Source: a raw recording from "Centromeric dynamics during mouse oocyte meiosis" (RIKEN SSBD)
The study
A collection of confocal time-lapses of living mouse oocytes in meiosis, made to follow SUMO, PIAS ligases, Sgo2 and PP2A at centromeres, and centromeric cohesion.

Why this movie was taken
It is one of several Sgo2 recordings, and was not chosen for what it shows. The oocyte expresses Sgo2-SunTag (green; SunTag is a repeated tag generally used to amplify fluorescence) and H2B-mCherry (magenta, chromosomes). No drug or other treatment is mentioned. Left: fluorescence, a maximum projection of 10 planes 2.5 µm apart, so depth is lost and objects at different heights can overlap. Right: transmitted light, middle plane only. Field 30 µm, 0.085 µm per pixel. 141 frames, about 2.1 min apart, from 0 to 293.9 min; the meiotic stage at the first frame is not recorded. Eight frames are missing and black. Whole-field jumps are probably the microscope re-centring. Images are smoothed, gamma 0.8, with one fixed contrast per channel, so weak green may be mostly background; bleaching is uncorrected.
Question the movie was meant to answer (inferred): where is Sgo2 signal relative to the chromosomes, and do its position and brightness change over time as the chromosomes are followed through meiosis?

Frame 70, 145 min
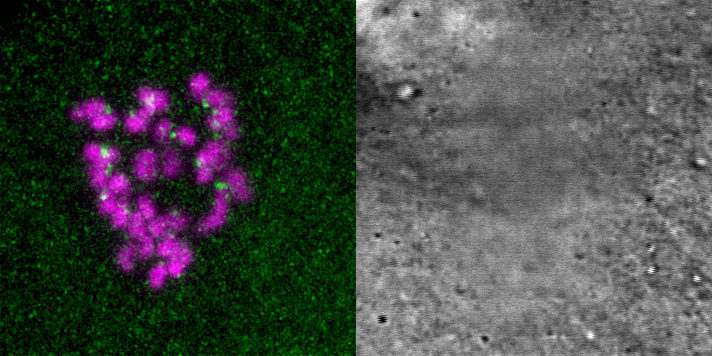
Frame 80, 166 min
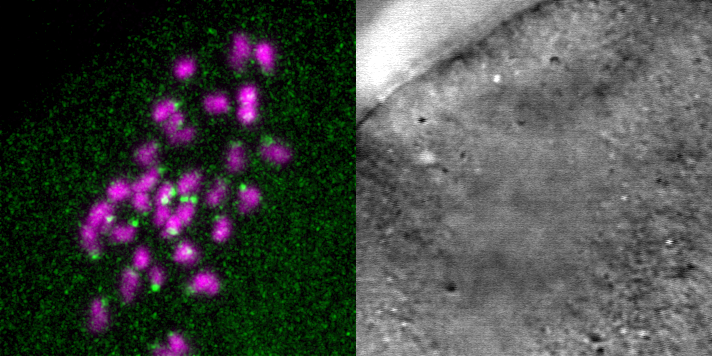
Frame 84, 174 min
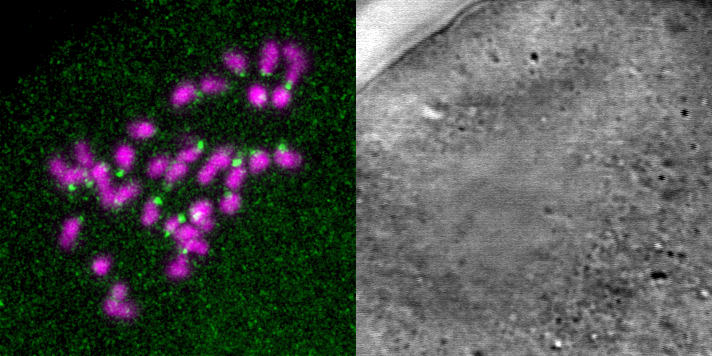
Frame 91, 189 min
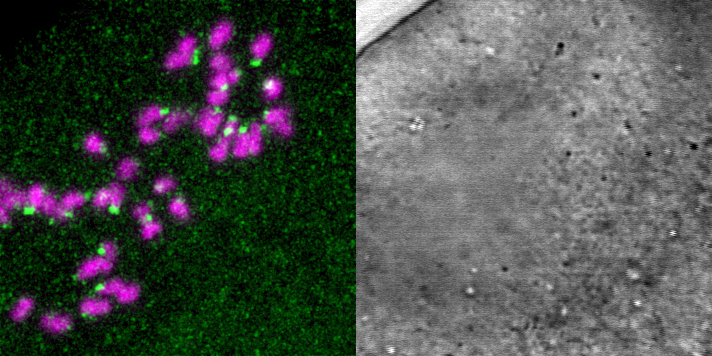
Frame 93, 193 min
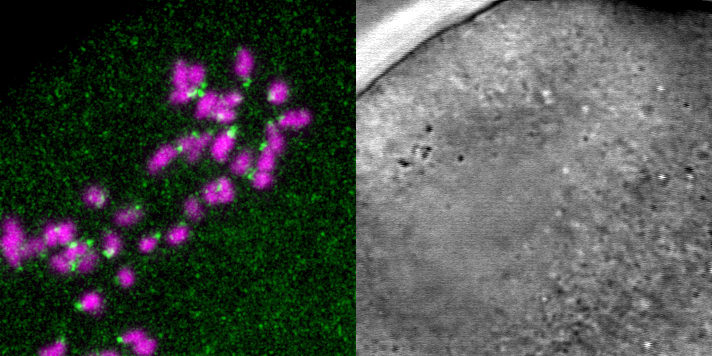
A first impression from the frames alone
A joined pair parts into two equal bodies that both keep Sgo2-SunTag. Seen: two bodies joined end to end since at least 164 min come apart at 172-174 min, about 2 µm between centres. They are about 3.5 µm apart at 178 min and 4.5 µm at 181 min, and each carries about 3% of the set's H2B signal. Sgo2 signal stays at or beside their inner ends. Inference: one dyad probably loses centromeric cohesion outside a synchronous anaphase II, which would mean Sgo2 presence does not guarantee cohesion.

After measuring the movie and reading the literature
Two touching chromosome bodies drift apart
In one mouse egg whose chromosomes had already scattered, two touching chromosome bodies drifted apart, but other bodies in the same egg also parted and met, so this one parting does not show that the glue between sister copies was lost at that moment.

The deciding tests cannot be run: this copy has no depth, no kinetochore marker and no cohesin marker. Whether the two bodies were sisters is therefore untested.

What is seen is one pair in one oocyte. After meiosis I the chromosomes form a tight ball, then scatter from about 145 min while Sgo2-SunTag spots return. Two bodies 1.4-1.6 µm apart at 166-172 min are 3.45 µm apart at 178.5 min and 4.69 µm at 181 min. The projection could have made them look joined when they lay at different heights; it could not have made the final gap. The joined phase is traceable for only four or five frames, and the pair turns by a right angle between two frames.

The supporting details are weaker than reported. The left body keeps an inward Sgo2 spot in frames 84-87. The strong spot near the right body faces elsewhere at 84-86 and then lies on a neighbour's tip, so Sgo2 is shown on one of two bodies. Their similar H2B is not diagnostic: 42% of all pairs match as closely as this pair at its least equal in frames 80-87, and touching pairs do no better.

Just before the event the set already resolves into 30-33 bodies, nine of them isolated, most of chromatid size at frame 80 but only five of nine at frame 79. Many sisters had probably parted already, although some two-body units could be intact dyads. Bodies elsewhere in the egg also meet as well as part.

One measurement goes against my reading. With intermediate tracking, partings outnumber joinings in this movie, 26 to 12 distinct events; in the comparable oocyte L14 they are 25 to 20. Loose and strict tracking show no excess in main. The excess fits either a spreading set or continuing sister separation. Neighbours also face each other with Sgo2 on both sides more often than chance (7.5% against 3.1%). Tracker error is large: metaphase I in L8, where nothing should part, still gives 9 of 75.

I favour temporary contact or overlap (about 0.6) over a true last separation (about 0.25), and cannot exclude the latter. The raw z-stack would be the first test.

The general idea is known. Mouse metaphase II cohesin has been reported to lack robust protection although Sgo2 is present (PMC12436617), and aged eggs carry more SGO2 with weaker protection (PMC8967304). What is left as new is only an unproven live example. The probable source, Ding et al. 2018, could not be opened. Why the chromosomes scatter in this movie and in L14 is not stated in the record.

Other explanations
(a) True last separation of one dyad, about 0.25. For: monotonic parting over 4 frames, inner-facing spot on the left body, net excess of partings in this movie. Against: joined history only from frame 79, right body's spot not shown to be its own, H2B match not diagnostic. The tests that would decide (3D tracks, kinetochore count, Rec8) cannot be run.
(b) Two small whole dyads parting, about 0.07. 3% also fits chr16-18 dyads (established lengths). Against: 27-40 segmented bodies, median 33, over 64 frames, though a dyad with spread arms could count as two.
(c) Mis-linking at frames 83-84, about 0.08. The strict tracker makes the same link and the local body count is kept, but the 90-degree turn is unsampled.
Tracker errors limit all rates: in L8 metaphase I, where sisters and homologues should not part, the mid tracker still gives 9/75 partings and 14/88 joinings, and the strict one 2 and 1.

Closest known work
Nearest opened: PMC12436617 (passages). It reports that mouse metaphase II cohesin lacks robust protection and single sisters form when separase is uninhibited, although Sgo2 is described as back at high levels. Same: Sgo2 presence does not guarantee cohesion. Differs: genetic manipulation and spreads. What is left as new is only a live, unproven example of one pair.
PMC8967304 (first part opened): ageing ovulated mouse oocytes have more SGO2, less PP2A and weakened protection; fixed cells.
PMC5454377 (passages): premature sister separation in MII, 63% of old v 8% of young oocytes; passages read do not track Sgo2.
PMC8629431 (passages): live conversion to single chromatids after meiosis I when centromeric REC8 is cleaved; engineered.
PMC8013787 (passages): arrested MII spreads show 20 dyads.
PMC7617652 (abstract only): SGO2 bridge and its loss with age in human oocytes.

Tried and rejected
Balance of partings and joinings as a refutation: rejected, because it depends on tracker stringency. Main gives 49/293 v 48/269 (loose), 30/120 v 14/105 (mid), 4 v 4 distinct (strict; the target is listed twice among 5 hits). L14 gives 42/312 v 57/329, 29/113 v 23/105 and 0 v 3. Comparing whole distance distributions forward and reversed gave p 0.16 in main and 0.77 in L14.
H2B equality as evidence for sisters: rejected, no more common in touching pairs.
The 'both facing' figure of 0.00 in a check was a coding error and is replaced by a check.
Isolated-body count: 0-2 at metaphase I and interkinesis in main and 0-1 in L8, up to 10 after scattering, so it detects scattering. It does not identify chromatids.

